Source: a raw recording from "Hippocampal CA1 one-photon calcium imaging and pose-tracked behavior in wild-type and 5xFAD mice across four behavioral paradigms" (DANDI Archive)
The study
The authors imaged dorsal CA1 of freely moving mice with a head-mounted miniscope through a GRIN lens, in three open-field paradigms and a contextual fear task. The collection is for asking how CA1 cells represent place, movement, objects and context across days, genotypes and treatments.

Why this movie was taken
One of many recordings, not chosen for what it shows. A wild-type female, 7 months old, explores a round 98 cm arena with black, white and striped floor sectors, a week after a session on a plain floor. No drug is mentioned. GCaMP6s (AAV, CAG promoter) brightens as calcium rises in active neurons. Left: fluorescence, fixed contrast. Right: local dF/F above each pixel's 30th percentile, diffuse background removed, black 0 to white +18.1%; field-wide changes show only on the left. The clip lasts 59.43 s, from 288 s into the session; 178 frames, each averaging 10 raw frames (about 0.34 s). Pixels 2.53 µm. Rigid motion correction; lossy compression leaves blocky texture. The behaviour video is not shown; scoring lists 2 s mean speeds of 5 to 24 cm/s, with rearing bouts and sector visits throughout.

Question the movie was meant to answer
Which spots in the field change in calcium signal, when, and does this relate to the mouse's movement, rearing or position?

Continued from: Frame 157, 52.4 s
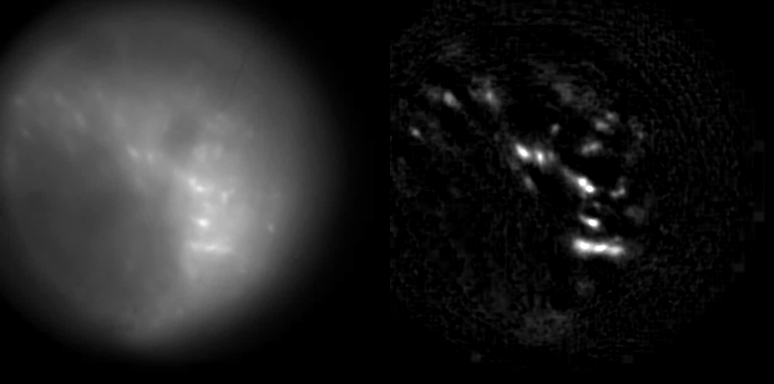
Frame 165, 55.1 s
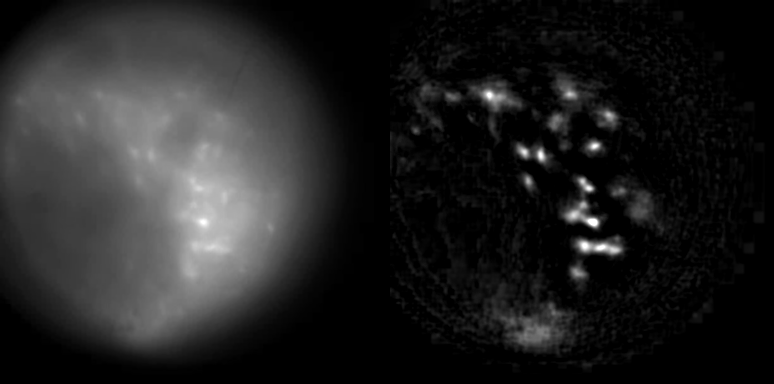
CA1 shifts activity within the chain rather than ending it: earlier leaders decay while adjacent cells join. The three-cored source holds near saturation until about 54 s and only then begins to dim, while the double core above it loses roughly 30%, consistent with GCaMP6s decay with tapering firing. Between them, the saturated soma holds its level, probably through repeated spiking, while a forked source on its side toward the dim region builds steadily from about 53.4 s. That slow climb and uneven shape suggest overlapping cells recruited locally.

At the dim-region border, the leading soma fades, then its neighbour overtakes it by 55.1 s as a cell below strengthens. A compact source also resolves below the three-cored group then, and cells around the dark patch become more distinct from 54.7 s. These last changes come late in or just after a rear scored at 54.0-55.0 s, but the forked source began before it, and no abrupt field-wide step accompanies this rear.

Two broad hazes, at the far rim of the dim region and outside the chain, also grow, the far-rim one by about a third in raw fluorescence. They are probably defocused cells or neuropil, although tissue movement remains possible. The mixed rises and fades still argue against one uniform drive.

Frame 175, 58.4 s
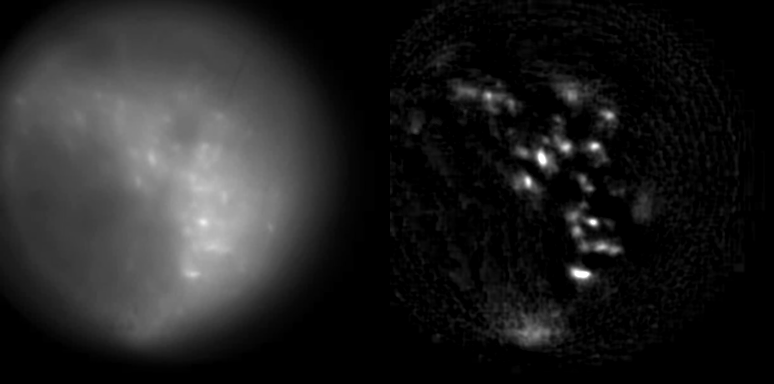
CA1 moves its peak activity to the inner and outer ends of the chain as the middle fades. The compact source below the three-cored group climbs steadily from 55.1 s, saturates by about 57.4 s and also brightens in raw fluorescence. This sustained rise favours repeated firing. The three-cored group dims throughout, and the forked source also declines. The soma between them loses its lead only gradually, so its firing probably tapers.

At the dim-region border, the former leader keeps fading while its neighbour saturates by 57.4-57.8 s, with the cell below strengthening shortly after. Hazy spots between this pair and the dark patch appear by 56.7 s, and one sharpens into a probable soma by 58.4 s; the patch itself keeps its size, so a focus change is not needed.

A rear is scored at 56.3-57.9 s, and raw fluorescence across the whole field steps up by 4-7% from 57.1 to 57.8 s, then falls away by 58.4 s. The local traces do not share that shape: some climb through the rear and others fade through it, so they are not copies of the glow. The outer haze weakens while the far-rim haze largely persists, so the two probably have separate sources. These opposing trends fit changing participation of separate cells, of which only those rising during the rear could be responding to it.

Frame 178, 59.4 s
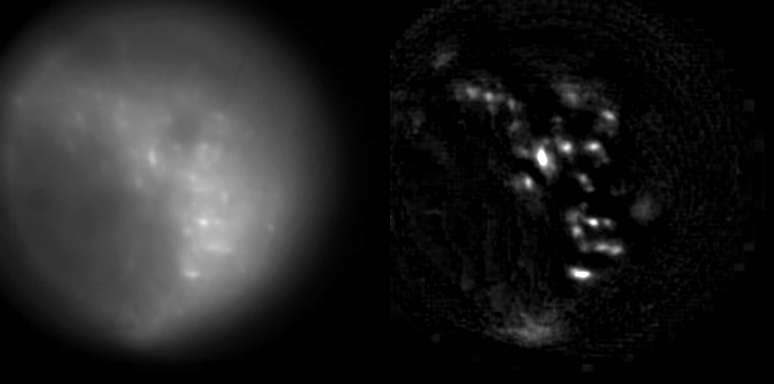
CA1's active set barely turns over in this last second, but the two cells at the dim-region border part ways. The saturated neighbour keeps its lead and its clipped core roughly doubles in area, so it is probably still firing, although clipping hides its true peak. The cell below it dims by 58.8 s and does not recover, so its late strengthening was short-lived. At the outer end of the chain, the compact source stays saturated and the soma above the three-cored group holds level, while that group keeps dimming, by up to a quarter. One second is short relative to GCaMP6s decay, so a steady signal here cannot distinguish continued spikes from lingering calcium.

The far-rim haze weakens while the outer haze persists and becomes rounder, supporting separate sources, although tissue movement could still contribute. Field-wide fluorescence drifts down after the rear that ended at 57.9 s, yet the border neighbour still strengthens, so its rise is local.

The active cells therefore change independently of one another and of the diffuse signal to the end. That is compatible with place coding, and the neighbour's continued growth after the rear, at about 6 cm/s, does not require rearing, but one clip cannot identify a place field.

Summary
CA1 neurons combine input from CA3 and entorhinal cortex under local inhibition. GCaMP6s turns their bursts into transients that outlast firing, so each frame shows recent activity. Across the minute, small groups take turns. Two neighbouring cells lead at 0 s and fade over about 6 s, and a field-edge cell saturates by 6-8 s and falls to about a fifth by 14 s. One source in the brightest tissue climbs from about 15 s, is brightest near 19.5 s, then decays almost to baseline by 29.5 s. A field-edge group is active around 20 s and a neighbouring inner pair by 26-30 s. Activity next passes to the dim-region border (30-38 s), cells below the dark patch (40-44 s), and a border soma (43-47 s). From 50 s a chain of cells activates, with its lead shifting until the end. Slow rises probably reflect repeated bursts, and uneven fading within groups implies separate firing histories. Separately, raw fluorescence rises across the whole field in brief steps of about 5-10%, which the dF/F panel removes. Large background fluctuations are a known feature of one-photon microendoscopy [PMC5871355].

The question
The movie answers the first part. It shows clearly which spots change and when: the neighbouring pair at 0 s, the strong source and field-edge group at 19.5 s, the inner edge pair at 30.2 s, the border soma and a source low in the bright tissue at 46.7 s, and a border soma and the chain's outer end at 59.4 s. Many of these also brighten in raw fluorescence, so baseline subtraction alone did not create them. Exact cell counts remain uncertain where sources overlap or clip.

Compared with the scored behaviour, local activity is not generally tied to rearing: 44% of 108 local onsets fall in or just after a rear, against 42% expected by chance. The strong source surges during the rear at 17.9-19.7 s but does not rise in any later rear, and the chain switches on at 50-51 s with no rear and steady speed. The diffuse field-wide signal does relate to behaviour: four of its six sharpest peaks (19.5, 39.6, 47.3 and 57.8 s) fall in rears, and the other two (7.1 and 42.6 s) come while the mouse is by the wall. Several other rears have no such step. A few cells start during sector visits, but one minute gives too few visits to establish place coding.

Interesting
1. The source at 19.5 s clips even in raw fluorescence, and its glow spreads over 100 µm, against about 25 µm for a compact soma. It could be several neighbours firing, one intensely bursting defocused cell, or, since CAG is not neuron-specific, a glial event. I am confident the signal is real but not of its origin. Unclipped traces, source extraction and two-photon imaging with cell-type markers could separate these.

2. The field-wide steps switch on and off within about a second, faster than local sources fade, and reach tissue with no local activity. A session of the same mouse on a plain floor shows them too, most clearly in rears at 25.9 and 45.7 s but also at 52 s without one; recordings from three other mice give at best a weak link. Head tilt changing light collection, stray light, blood volume or brief neuropil activity could cause them. I am confident of the steps, moderately of the rearing link. A calcium-independent fluorophore and head-mounted accelerometer would test it.

3. A site low in the brightest tissue is active at 30.2 s and again, saturated, at 59.4 s. One cell may be responding to a repeated place or action. The shared site is fairly clear, the shared cell less so. Footprint matching and aligned tracking across the session would test this.

4. One cell near the field edge has just two clear transients, starting around 13 and 36 s, both at visits to the first black sector. It is the best place-cell candidate here, but both visits include a rear and it was picked from about 70 sites. Visits across the whole session, with and without rearing, would decide.

